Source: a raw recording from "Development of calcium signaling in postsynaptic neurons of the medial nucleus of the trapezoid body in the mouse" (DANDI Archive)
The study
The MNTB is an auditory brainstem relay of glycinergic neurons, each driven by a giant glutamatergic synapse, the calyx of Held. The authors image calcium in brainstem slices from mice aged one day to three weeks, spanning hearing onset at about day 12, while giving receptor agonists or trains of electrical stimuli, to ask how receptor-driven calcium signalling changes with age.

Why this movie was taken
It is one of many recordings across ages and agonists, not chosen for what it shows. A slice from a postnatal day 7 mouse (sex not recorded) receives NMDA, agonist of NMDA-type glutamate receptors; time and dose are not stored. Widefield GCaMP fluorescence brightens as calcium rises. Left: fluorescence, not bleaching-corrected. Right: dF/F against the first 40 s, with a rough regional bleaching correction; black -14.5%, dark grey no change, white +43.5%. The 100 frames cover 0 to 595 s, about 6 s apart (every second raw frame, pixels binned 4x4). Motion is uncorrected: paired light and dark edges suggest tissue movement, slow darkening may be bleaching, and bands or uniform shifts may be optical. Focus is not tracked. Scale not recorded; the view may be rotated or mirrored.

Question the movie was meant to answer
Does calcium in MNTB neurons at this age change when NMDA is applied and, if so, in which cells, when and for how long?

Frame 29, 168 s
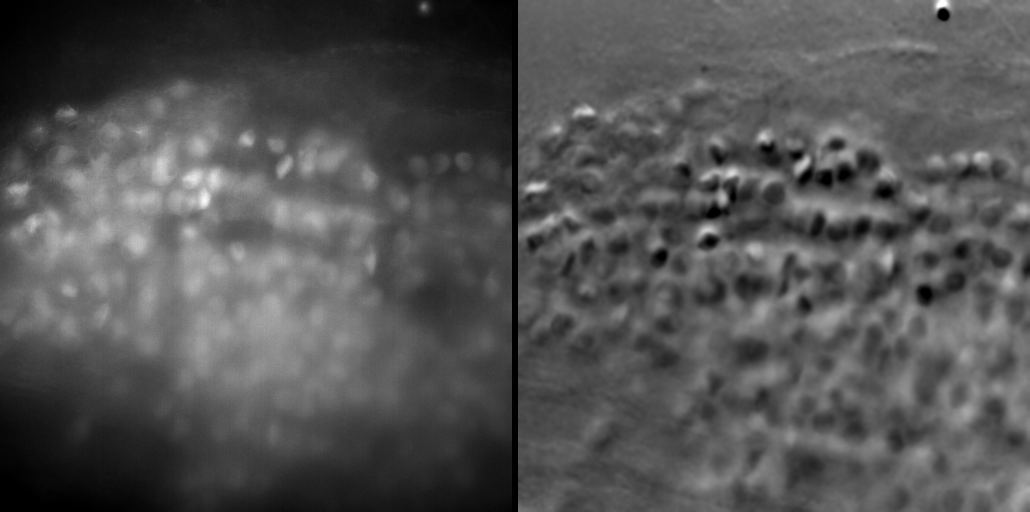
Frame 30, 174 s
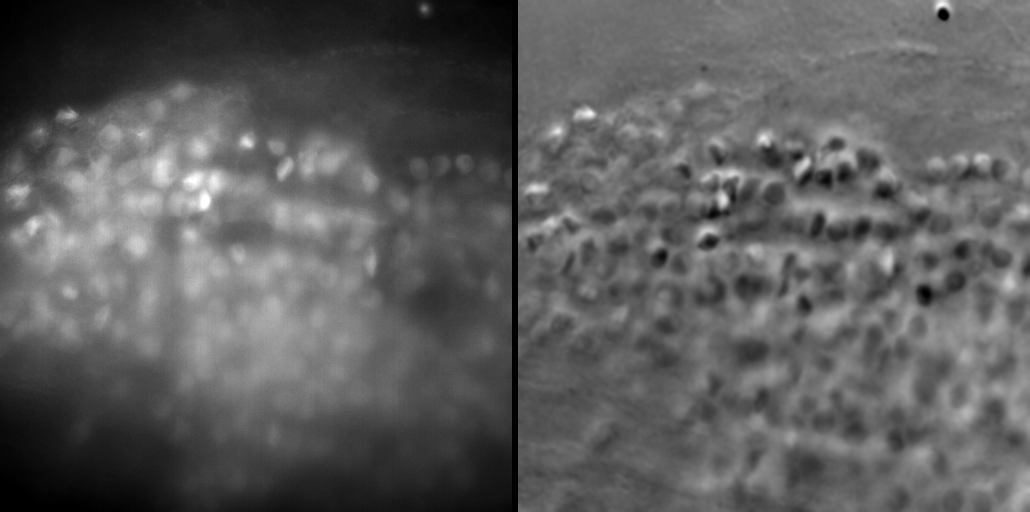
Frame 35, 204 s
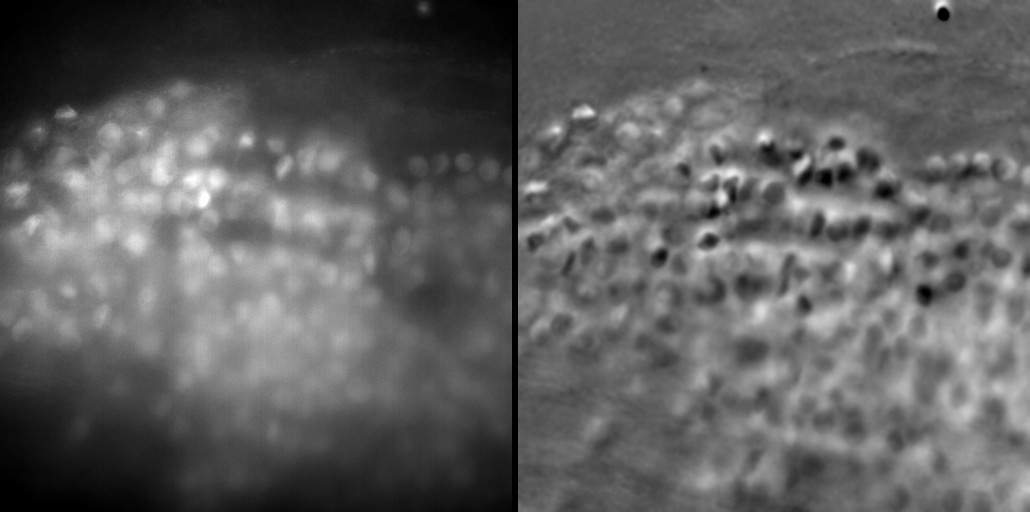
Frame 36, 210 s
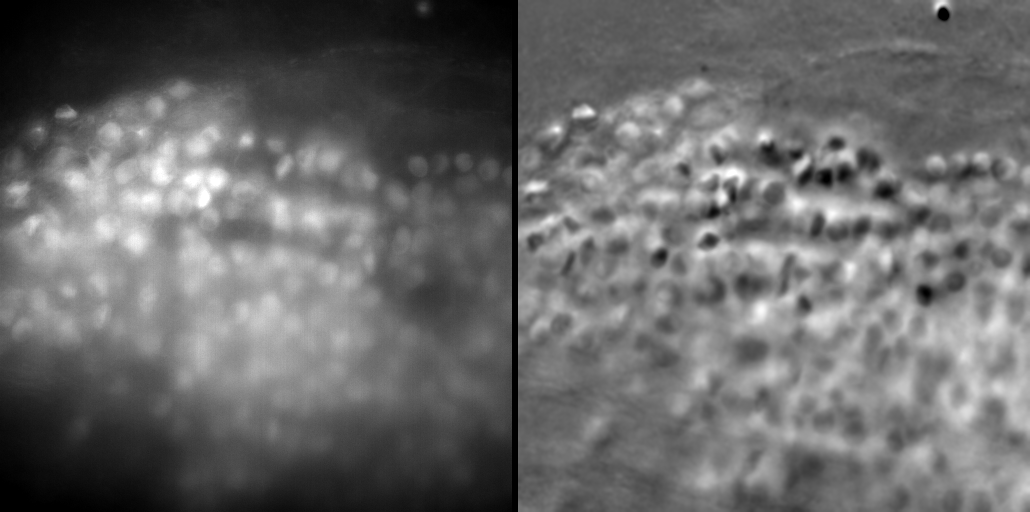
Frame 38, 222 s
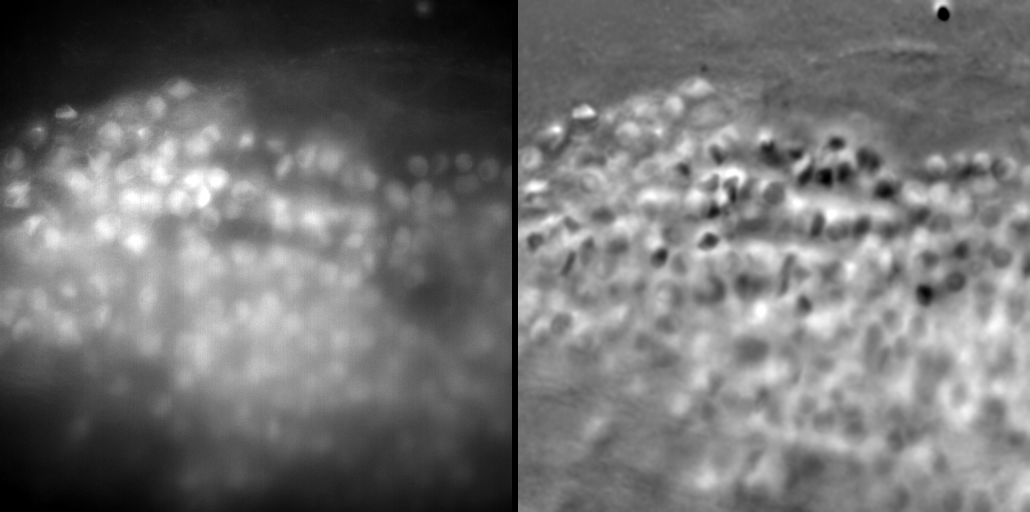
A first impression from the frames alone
Calcium rise in two phases: a scattered flank-first onset, then a near-synchronous surge across the nucleus. Seen: about ten scattered somata near one end of the upper flank brighten by 168 s and the flank joins by 174 s. Light builds slowly to 204 s, then the quickest single step (204-210 s, continuing to 216 s) lifts flank, rows and deep field together while the outside tissue hardly changes and the slice barely moves. Known: depolarisation relieves magnesium block of NMDA receptors and opens voltage-gated calcium channels. Inference: the surge may be a regenerative or network-wide depolarisation added to direct NMDA-receptor entry. A second step in drug concentration would look the same.

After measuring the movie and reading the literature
Two-step calcium rise after NMDA, one slice
In one week-old mouse brainstem slice given NMDA, light from auditory relay neurons rose in two steps about 40 seconds apart with a flat pause between them; none of three other responding slices clearly did so, the first step came with tissue movement, and uneven drug delivery could explain it.

MNTB neurons of one P7 slice were bathed in NMDA. The first reader saw scattered early cells, a slow build, then a surge at 204-210 s, and suspected a regenerative event. The tests that could decide this (tracer, flow record, blockers, electrode) do not exist for this file, so the cause is untested.

Two steps are there in this movie. In rows untouched by the rig's flicker, raw fluorescence climbs from 162 to 174 s, stays flat to 198 s, then climbs to about 220 s. One detector finds this in 89 of 100 blocks, and the plateau survives subtraction of haze measured outside the nucleus. About a dozen of 172 somata, mostly left and upper left, brighten above their surround by 168 s.

Several measurements weaken the cellular reading. The first step is not a slow prelude; raw, it equals the second, though haze subtraction makes it smaller. It comes with drift, a two-pixel recoil, refocusing and added light outside the nucleus. Resolved above their surround, 74 of 172 somata rise in the first step (null 14), 38 in the second, and only 30 in both, while 30 fall in the second. Much of the second step is therefore light shared with the surround, which widefield imaging cannot assign to cells. The flank leads in the first step, but its lead in the second is not significant once haze is removed, and all lags are shorter than one frame. Leaders of the first step do not lead the second.

It does not clearly repeat. Of three other responding movies, 149 (P7) is negative (0 of 76 blocks), 293 (P14) is negative (1 of 100), and 116 (P7) is ambiguous: 11 of 26 weakly responding blocks pass, at a moment of apparent flicker. Two P21 movies show no response. First responses come at about 160-175 s in all four responders, consistent with arrival of solution.

Best guess, about 45%, is stepwise drug arrival over ordinary receptor-driven entry. Chamber exchange should take 10-15 s, so a pause near 30 s implies disturbed flow, which the recoil fits; but the second step has no movement, and a swelling response could itself move tissue. A regenerative surge (about 22%), an optical or mechanical first step (about 16%) and a spreading-depolarisation-like event (about 11%) remain.

The source paper, the nearest known work, plots 8-cell traces, amplitude and area; its searched text mentions no two-step response. Two-stage behaviour is known in glutamate-treated cultures and anoxic postnatal cortex. What is left as new is one unrepeated time course.

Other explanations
1. Regenerative or network depolarisation (Mg unblock, voltage-gated calcium channels) as phase 2. About 22%.
- For: near-synchronous (10-90% of block half-rises 206-211 s) in still tissue, with 1.3 mM Mg present.
- Against: phase 1 is about as fast; clear in 0 of 3 other responders; only 38 of 172 somata rise above their surround in it; no blockers.

2. Optical or mechanical contribution making the apparent first step. About 16% as the whole cause; a partial contribution is shown.
- For: haze, recoil, refocus.
- Against: 74 of 172 somata rise above their surround (null 14), and the plateau survives haze subtraction.

3. Spreading-depolarisation-like event. About 11%.
- For: extranuclear haze, movement, flank-first order in phase 1, lasting loss of sharpness.
- Against: order is below the frame interval and not significant haze-free in phase 2; blur began before the response; no electrical record.

4. Calcium extrusion, desensitisation or inhibition by the co-applied glycine causing the pause. About 6%. Untested; does not explain why other slices lack it.

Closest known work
Nearest: PMC13679670 (source; opened). Same: P7 MNTB, bath NMDA, GCaMP6f, robust rise. Differs: reports amplitude and area only. What is left as new is the two-step time course in one slice.

PMC9313431 (opened, passages). Same: a first NMDA-receptor calcium rise followed by a separate later one (delayed calcium deregulation). Differs: cultured cortical neurons, glutamate, loss of homeostasis, random timing per cell.

PMC10034194 (opened, passages). Same: postnatal slices, two-stage depolarisation with a pause, tissue displacement. Differs: oxygen-glucose deprivation, membrane potential, pause of up to tens of minutes, thought desynchronised between cells.

PMC9140167 (opened, passages). Same: NMDA on newborn rat brainstem slices enhances synchrony. Differs: locus coeruleus, field potential, about 1 Hz rhythm.

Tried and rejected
- Lamp gain as the cause of phase 1: rejected by fine-texture gain 0.99, a test that detects known flicker.
- A flash outside the nucleus that decays by 192 s: rejected, the fall matches the row-flicker template.
- Haze as the sole cause of the two steps: rejected, the plateau and second step survive subtraction, though phase 1 shrinks.
- Saturation: at most 0.15% of pixels at ceiling.
- Same cells or places leading both phases: block half-rise times uncorrelated (rho=0.04, p=0.62); the 12 earliest cells rise more in phase 1 (12.8 vs 6.5%) but not in phase 2 (5.7 vs 7.6%).
- A flank-first order in phase 2: block rho=0.50 not supported haze-free (rho=0.21, p=0.11).
- A general feature of NMDA wash-in: 149 and 293 negative; 116 ambiguous.
- Processing of the excerpt: 4x4 binning and keeping every second frame cannot create a 25-30 s plateau, but they do prevent ordering within 6 s. The dF/F bleaching correction is not involved; raw-panel values were used. Widefield depth averaging mixes out-of-focus cells into every soma.
- Cannot be run: full frame rate, depth-resolved traces, tracer, blockers.

